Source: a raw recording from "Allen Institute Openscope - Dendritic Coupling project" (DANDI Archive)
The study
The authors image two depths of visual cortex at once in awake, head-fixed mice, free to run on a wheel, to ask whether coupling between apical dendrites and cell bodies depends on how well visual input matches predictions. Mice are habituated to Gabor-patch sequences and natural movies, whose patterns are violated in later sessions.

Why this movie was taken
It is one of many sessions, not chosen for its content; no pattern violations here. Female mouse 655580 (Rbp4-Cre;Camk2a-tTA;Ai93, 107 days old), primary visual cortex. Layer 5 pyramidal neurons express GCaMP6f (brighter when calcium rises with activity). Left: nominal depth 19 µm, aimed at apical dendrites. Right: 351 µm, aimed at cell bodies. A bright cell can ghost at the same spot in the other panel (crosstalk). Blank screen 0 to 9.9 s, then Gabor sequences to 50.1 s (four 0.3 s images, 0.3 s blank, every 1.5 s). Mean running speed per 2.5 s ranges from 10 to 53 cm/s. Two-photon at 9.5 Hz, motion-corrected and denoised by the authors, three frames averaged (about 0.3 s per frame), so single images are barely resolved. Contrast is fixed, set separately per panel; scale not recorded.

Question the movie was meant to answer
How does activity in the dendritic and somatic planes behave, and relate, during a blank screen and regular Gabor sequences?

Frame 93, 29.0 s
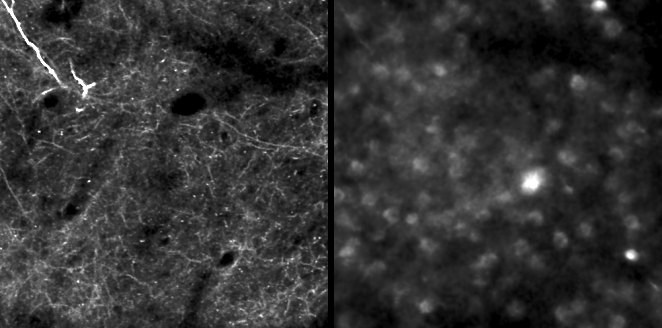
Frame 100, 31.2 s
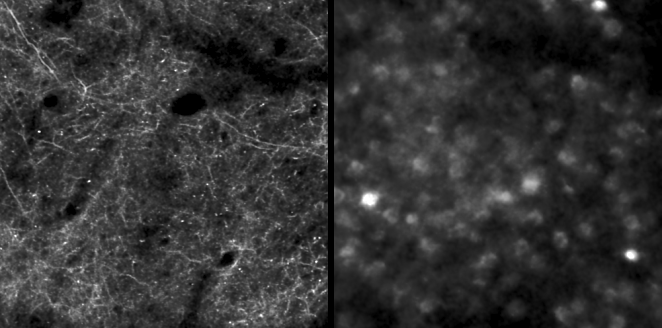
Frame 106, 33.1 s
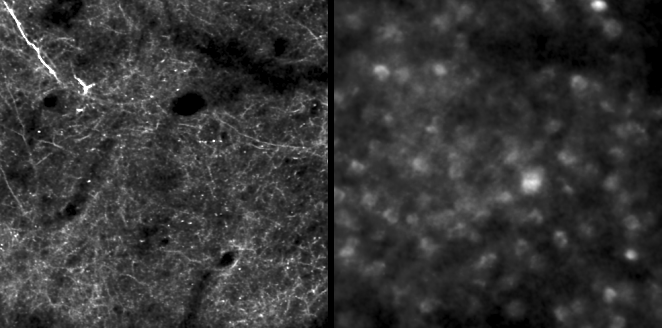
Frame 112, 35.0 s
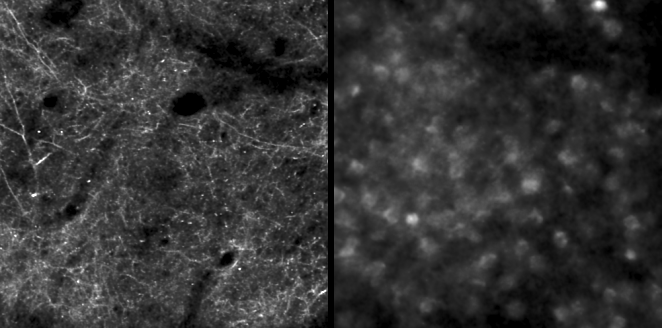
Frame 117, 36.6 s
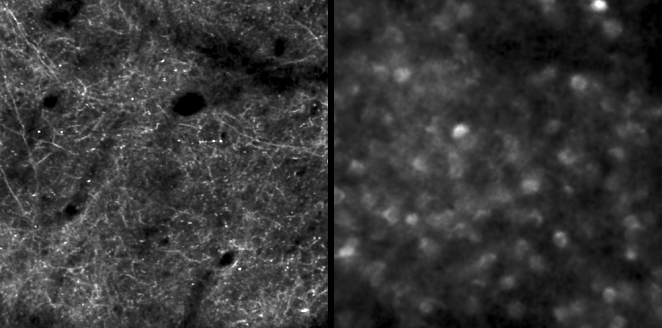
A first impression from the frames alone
The same long dendrite and the same offset deep source fire together twice, the source outlasting the dendrite. Seen: the process and fork become intense at 28.7-29.3 s and 33.1-33.4 s. Each time the signal at the large soma's site grows and shifts to the same offset position, which it does not do in the large soma's own bouts at 17-21 s. The deep signal peaks with or just after the dendrite and decays later. Known: thin dendrites can clear calcium faster than somata. Inference: a second cell body overlaps the large soma and owns this dendrite. This is the best soma-tuft pair in the movie, and automatic segmentation could merge it with the large soma, corrupting coupling estimates for both cells.

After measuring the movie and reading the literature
Hidden deep source beside bright cell follows one dendrite
In one 50-second recording of mouse visual cortex, a spot that looks like one bright deep cell behaves as two calcium sources, and the second lights up both times (2 of 2) that one particular surface dendrite fires; a second recording of the same place did not settle whether the pairing holds.

Layer 5 pyramidal cells send an apical trunk to the brain surface, where it branches into a tuft. The first reader saw one surface process and its fork fire twice, each time with a deep source displaced from a large bright soma.

What could not be done comes first. Identity needs a traced z-stack or the whole session, and neither is available. The one other movie of the same field does not confirm the pairing: the fork fires once there and the deep site brightens with it, but demixing splits that light between both sources (soma 70, offset 55), the site also fires with the fork silent, and about 12 of 107 deep sites rose together.

Within the movie the observation holds in 2 of 2 events. When the large soma fires alone, the added light is centred on it; at about 33 s it is centred some 5 px away, with the upper side 2-3 times brighter than the lower, not 3-4 times dimmer. No deep pixel is clipped then, and the rest of the plane moves 0.1 px or less. Blind factorisation finds an offset source and a soma source in 6 of 6 runs. The offset trace follows the process (r=0.83, 0.91 with the deep signal a frame later), the soma's does not (0.11), and no circular shift matches. It is the only deep site rising at both events. Ghosting is about 10 units and lies elsewhere.

"Outlasting" is true only in part: the deep half-decay is longer in the first event (0.63 against 0.24 s) and equal in the second, where the deep peak is a frame later. Three-frame averaging limits this timing, and deep signals do not generally outlast tuft signals in these movies. Slower somatic kinetics are already published (PMC6974354).

So two overlapping sources are seen (about 90%). That the offset one and the process are one neuron is inferred (about 65%). Chance stays live: some site among ~95 rises >150 units at two random times in 12.5% of draws. A cell body is not shown; a deeper neuron's trunk would also fit, and the soma's own trunk is not excluded.

The biology is ordinary: tuft events with somatic events are the rule in traced V1 layer 5 cells (PMC6974354), and contamination between neighbouring sources is well described (PMC8815790). No paper on this dataset was found. What is left is one named site, in one mouse, where a coupling analysis should check for two merged sources; whether the authors' segmentation merges them was not tested.

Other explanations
1. Chance co-activity of unrelated cells, about 20%: supported by the any-site rates above and by the other-day event involving many cells; against it, no other site rose at both events here. 2. One neuron, the large soma plus its own proximal trunk, about 12%: a cell-wide event should light its soma, yet the event-1 footprint explains frame 107 with zero soma weight; not excluded, because that footprint could contain soma light, and the other-day images do not separate the parts. 3. Ghost from the tuft plane, under 2%. 4. Motion or focus change, under 3%: in-plane shift 0.1 px or less; axial shift was not measured separately, but only this site changes shape in the difference images. 5. Clipping of the soma moving its apparent centre, under 3%: event 2 has no clipped deep pixels and the largest offset. 6. The authors' denoising or our 3-frame averaging and panel shrinking: averaging can make close events look simultaneous and blurs the lag, and denoising can spread light in time or space; the raw data are not available. Neither readily makes a compact source displaced by ~5 px in 2 of 2 events; under 3%.

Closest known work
Nearest: PMC6974354 (Francioni 2019; opened, passages). Same: awake mouse V1 layer 5, two-plane GCaMP6; almost all tuft events also seen in the soma, about 40% of somatic events attenuate before the tuft, sibling branches r=0.92, rise and decay slower in soma. Differs: sparse labelling with traced z-stacks, overlapping dendrites excluded; here labelling is dense and identity is inferred from timing. PMC8815790 (TUnCaT; opened, passages). Same: laterally or axially adjacent sources give false transients, removed by NMF. Differs: traces of single cells, no tuft-soma coupling. PMC10860604 (opened, passages): Gabor-sequence pattern violations in the same area and depths; not paired within cells. PMC5661356 (ABLE; not opened, abstract): demixes overlapping cells. Left as new: only this particular site in this dataset.

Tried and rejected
Frames 18-20 as a third event: rejected, a different dendrite crosses the mask. Frame 78 of the other day as fork-without-source: rejected, a neighbouring process crosses the mask and the fork arms do not rise. The other-day event as an independent confirmation (claimed in my first draft): withdrawn, upper/lower ratio 1.57 at frame 46 is matched by 1.63 at frame 6 when the fork is silent, patches at frames 5 and 46 correlate 0.87, and demixing splits frame 46 between both sources. A general rule that deep signals outlast tuft signals: rejected, median half-decays 0.25 (tuft) and 0.31 s (deep) here, no consistent direction over six movies. Own tuft of the large soma: not identified (the seed map for its trace, a check, held undefined values and gave no cluster over 0.7). Registration of the long process on the other day: failed (patch r 0.19; fork r 0.58).

